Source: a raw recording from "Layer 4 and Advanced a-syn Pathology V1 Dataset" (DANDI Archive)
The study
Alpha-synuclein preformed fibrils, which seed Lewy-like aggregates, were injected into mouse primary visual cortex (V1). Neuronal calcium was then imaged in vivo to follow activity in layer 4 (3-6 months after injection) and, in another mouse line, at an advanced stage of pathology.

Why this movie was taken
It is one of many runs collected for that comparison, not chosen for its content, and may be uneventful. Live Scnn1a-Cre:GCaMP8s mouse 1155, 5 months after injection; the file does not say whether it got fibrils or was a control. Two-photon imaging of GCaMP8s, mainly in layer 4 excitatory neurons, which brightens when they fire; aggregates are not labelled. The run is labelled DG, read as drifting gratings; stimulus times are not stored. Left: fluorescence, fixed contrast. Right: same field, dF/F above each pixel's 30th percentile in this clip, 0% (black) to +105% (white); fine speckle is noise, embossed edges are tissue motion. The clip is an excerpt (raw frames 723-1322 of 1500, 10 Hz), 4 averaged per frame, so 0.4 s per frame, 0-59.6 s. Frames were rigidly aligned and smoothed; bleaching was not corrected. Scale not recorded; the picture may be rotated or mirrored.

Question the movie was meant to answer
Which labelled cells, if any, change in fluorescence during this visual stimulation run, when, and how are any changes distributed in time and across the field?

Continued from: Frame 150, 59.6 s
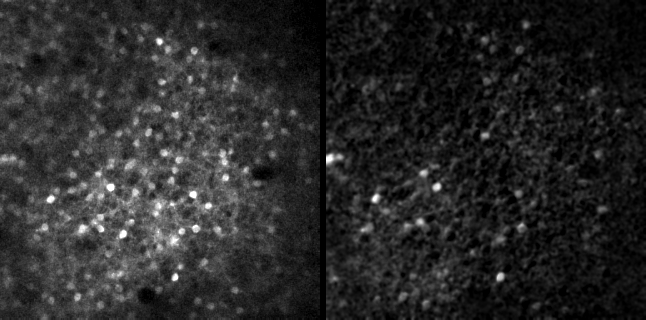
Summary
Layer 4 excitatory neurons relay thalamic input within visual cortex. When they fire, calcium enters and GCaMP8s brightens, then dims as calcium is cleared. Throughout the clip, this network worked through sparse, changing sets of cells. About twenty neurons were raised at 0 s; several quieted over two to three seconds, one stayed raised and flared again near 3 and 7.6 s, and other scattered cells took over through about 16 s.

From 18 s, one neuron built up and stayed near the top of the dF/F range until about 28 s, fading by 32.4 s, probably through continued spiking, while other cells came and went. A dense-region neuron flared with a thick process at 34.4 s, and its soma stayed raised beyond 42 s. Several adjacent neurons brightened together at 38.0-41.2 s.

Recruitments followed around 47, 50-52, 54-55 and 59 s, separated by lulls. They belong to a rhythm running through the whole clip: diffuse signal rises and falls about every 4.0 s, and new soma onsets cluster on its rising phase. Active neurites sharing the cells' drive are the likeliest source, with focus or blood flow possibly adding. The mouse's treatment is unknown, so none of this can be tied to pathology.

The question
The movie answers this largely, except for which stimulus caused what. Many individual neurons change, mostly scattered among silent neighbours, with occasional local groups (0 s, 38.0-41.2 s). Raised periods last from about a second to more than ten. In time, onsets are staggered within a surge but not random: about three quarters of the steep soma onsets fall in the same half of a 4 s cycle. The same mouse's spontaneous run shows no such period, while a grating run in another mouse does, so the gratings probably pace this activity. The best evidence for single cells is strong, cell-shaped dF/F matched by raw brightness: the long-lasting neuron at 22.8 s, the dense-region neuron at 35.6 s, and cells rising while the background was low or steady at 45.6, 49.6 and 58.8 s. Weak changes at 15.2, 42.4 and 59.6 s are doubtful because of movement. Without stimulus times, no response can be assigned to a particular grating or orientation.

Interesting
1. One neuron's plateau lasted over ten seconds. It is the middle cell of the trio active at 0 s, yet at 22.8 s its two partners were quiet. The plateau spans more than two of the 4 s cycles, so one preferred grating is unlikely to explain it alone. Sustained drive, intrinsic bursting or poor calcium clearance could. I am confident of the plateau, not its cause. Simultaneous electrical recording would separate spiking from slow clearance.

2. Some neurons recur. A lower-corner cell is raised at 0, 22.8 and 48.0 s. Two neighbours near the sparsely labelled margin are modestly raised together at 0 and 35.6 s, but one reached about 90% near 32 s while the other stayed weak, which argues against tight coupling. Repeated presentation of a preferred grating could explain recurrence. Confidence is moderate for recurrence and low for coupling; stimulus logs and trial-averaged traces would test both.

3. The field-wide swing keeps a 4.0 s period for a full minute, although single lows arrive up to a second early or late. A stimulus clock explains this better than arousal, blood flow or focus drifting by themselves, but stimulus-locked movement or blood flow could still contribute to the diffuse part. Confidence is high for the period and moderate for its visual origin. Stimulus logs, pupil tracking and a calcium-independent reference fluorophore would separate these causes.

